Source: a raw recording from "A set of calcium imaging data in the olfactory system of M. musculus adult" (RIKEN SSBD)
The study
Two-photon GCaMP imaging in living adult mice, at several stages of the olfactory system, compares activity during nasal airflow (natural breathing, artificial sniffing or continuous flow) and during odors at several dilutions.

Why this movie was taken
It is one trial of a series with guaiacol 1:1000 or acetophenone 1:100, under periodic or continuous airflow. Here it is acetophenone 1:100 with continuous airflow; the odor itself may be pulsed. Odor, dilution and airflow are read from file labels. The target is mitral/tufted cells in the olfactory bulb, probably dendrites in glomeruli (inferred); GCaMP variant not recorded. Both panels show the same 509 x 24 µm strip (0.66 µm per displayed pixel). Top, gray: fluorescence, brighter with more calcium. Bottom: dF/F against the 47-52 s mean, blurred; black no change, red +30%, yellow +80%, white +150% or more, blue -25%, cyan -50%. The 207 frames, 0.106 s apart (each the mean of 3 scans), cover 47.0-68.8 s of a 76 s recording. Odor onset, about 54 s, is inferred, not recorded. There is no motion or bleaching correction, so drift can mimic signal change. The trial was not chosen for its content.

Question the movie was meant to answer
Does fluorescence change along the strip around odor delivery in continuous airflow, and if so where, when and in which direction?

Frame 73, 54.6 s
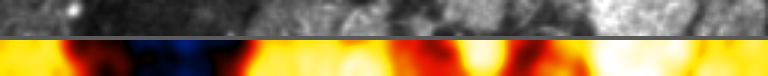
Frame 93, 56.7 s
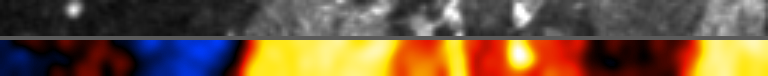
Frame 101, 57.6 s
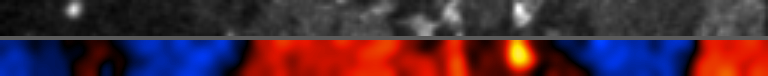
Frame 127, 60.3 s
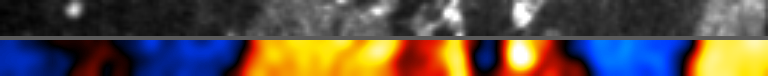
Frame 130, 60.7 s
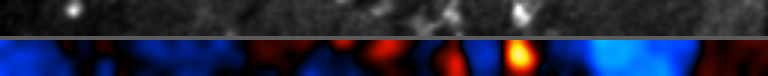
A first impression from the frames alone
The most strongly excited glomerulus-sized region reverses to the deepest suppression while odor pulses still drive both neighbouring groups. Seen: calcium is near 150% above baseline at 54.6-55.0 s, crosses baseline at about 56.8 s, reaches about -31% by 59.4 s and near -40% after the odor, with almost no 0.6 s bursts of its own. The tufts at the far end, directly adjacent, keep bursting to about 140%. Simple adaptation should return calcium toward rest, so going far below rest needs loss of tonic input, active inhibition or afterhyperpolarization. Inference: receptor neurons in depolarization block would remove both odor-evoked and resting glutamate and would explain the reversal and the missing rhythm together.

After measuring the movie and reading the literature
Strong odor silences a glomerulus while others pulse
In three of three trials with a strong odor, one glomerulus-sized patch in the mouse olfactory bulb flipped within about two and a half seconds from intense excitation to well below its resting calcium and nearly stopped following the odor pulses, while the patch beside it kept responding; why it happens was not tested.

No test of mechanism was possible: there is no axon, glutamate or drug data. What follows is one strip, presumably one mouse.

A glomerulus holds dendrites of mitral and tufted cells fed by one type of receptor neuron. Here one glomerulus-sized region answers acetophenone 1:100 with calcium at or above +149% (color scale clips), crosses rest at 56.9 s with odor still pulsing, reaches -31% at 59.4 s and -40% after odor. The region beside it swings between +33 and +140% with each 0.6 s pulse. The little rhythm left is strongest near the border with that region, so part or most is spill. The -40% is a minimum, as the detector offset was not removed. The image does not shift. A static spot dims by 14%, a quiet zone not at all; neither explains -40%.

The reversal occurs in 3 of 3 acetophenone trials and 0 of 3 guaiacol trials, where the same glomerulus follows the pulses and dips 7-11% afterwards. It is not one odd glomerulus: 3 of 5 excited regions reverse during acetophenone, and the other two fall about 25% once it ends. 'Deepest' depends on offset.

Periodic airflow gives the best clue. Before odor each airflow cycle makes a small wave here (2.0). After acetophenone it is at noise (0.07), then returns to 2.0 by 66-69 s with mean still -27%. The returning wave has its own timing and the pre-odor spatial shape, so it is not spill. After guaiacol about half persists. Joint failure of odor drive, airflow drive and resting calcium suggests loss of shared sensory input, because basal calcium depends on receptor firing and airflow and suppressed calcium usually comes with reduced glutamate.

Several measurements go the other way. This is one trial. The far-left glomerulus does not regain its rhythm and the small one barely does. The mid region loses its rhythm after guaiacol with calcium above rest. Lost spontaneous fluctuation occurs in all five excited regions and largely follows dimming. A quiet zone is suppressed by both odors, so odor-evoked suppression without excitation operates in this strip, although it ends soon after odor while this glomerulus stays low. Afterhyperpolarization fits poorly: guaiacol gives similar or greater integrated calcium with little undershoot. Long-lasting presynaptic inhibition remains open.

So the observation is confirmed; receptor-neuron block is plausible, not shown. Adaptation at high concentration and biphasic responses are in print; nearest opened is PMC8059884. The source paper could not be read. A test: image receptor axons here across dilutions under periodic airflow; block predicts axon rhythm lost only at high concentration.

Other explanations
1) Inhibition inside the bulb, including presynaptic inhibition of receptor axons: about 0.28. For: published model and data attribute weakened output of sensitive glomeruli to rising inhibition; the quiet zone in this same strip is suppressed during both odors in all six movies, so odor-evoked suppression without excitation exists here. Against: quiet-zone suppression is released within seconds of odor end, whereas FAR in trials 97/98 stays near -40% for more than 8 s with every neighbor silent. Long-lasting presynaptic inhibition would mimic input loss and is not excluded.
2) Afterhyperpolarization or calcium undershoot in mitral/tufted cells: about 0.1. For: mid and end undershoot to -25% after acetophenone without reversing during odor. Against as sole cause in FAR: integrated excitation 175-181 %s with acetophenone (slightly low from clipping) and 216-229 %s with guaiacol, yet undershoot -40 vs -7 to -9%; across glomerulus-trials r = -0.23.
3) Receptor inhibition by acetophenone after activation: about 0.05, not testable here.
4) Depolarization block of mitral/tufted cells: below 0.03; it should keep calcium high.
5) Bleaching, drift, focus, clipping, averaging, blur: below 0.02; zero shift, regional edges, 3 of 3 repeats, own-phase rhythm return.

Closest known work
Nearest opened: PMC8059884 (passages). Glutamate imaging on mitral/tufted dendrites; higher concentration gives stronger adaptation, biphasic responses in 3.5% of pairs, and suppressed calcium nearly always comes with glutamate below baseline; receptor adaptation is offered as one cause. Same: excitation then suppression, odor- and glomerulus-specific. Left as new: loss and later return of the airflow rhythm in the same glomerulus (1 trial).
PMC11908152 (opened): mitral/tufted glomeruli with non-monotonic concentration responses, acetophenone included, more often sensitive ones; attributed to inhibition and stated not to be rapid adaptation. Across concentrations, not within a trial.
PMC4585128 (opened): 30 s odor reduces later glomerular responses; nerve stimulation shows a peripheral cause. No below-rest phase in passages read.
PMC6666444, Lecoq 2009, 'Peripheral adaptation codes for high odor concentration in glomeruli' (not openable): known only through; probably the closest mechanism.
PMC13116878 (opened): resting glomerular calcium depends on receptor firing and airflow, so input loss should push calcium below rest.
PMC12236928 (opened): early-activated channels suppress late ones; FAR is an early one.
PMC7335155, PMC8474650, PMC5517565: passages read, none reports this.

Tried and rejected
- Drift or focus: best shift 0,0 px, all six movies.
- Bleaching: quiet zone recovers to rest; the static spot loses 4-14% after acetophenone, too little and partly explicable by spill.
- FAR's small remaining bursts as its own response: largely spill.
- Returned airflow rhythm as spill: rejected by phase and profile.
- Loss of spontaneous fluctuation as evidence of input loss: withdrawn, not specific.
- Postsynaptic calcium load as predictor of undershoot: weak.
- Rise speed as a clean predictor: far-left is an exception.
- Uniqueness and 'deepest': not robust.
- Absolute gray amplitudes across odors: display floors differ (14 vs 20 units), so only percentages and within-file changes are used.
- The probable source paper was not in the open collection.

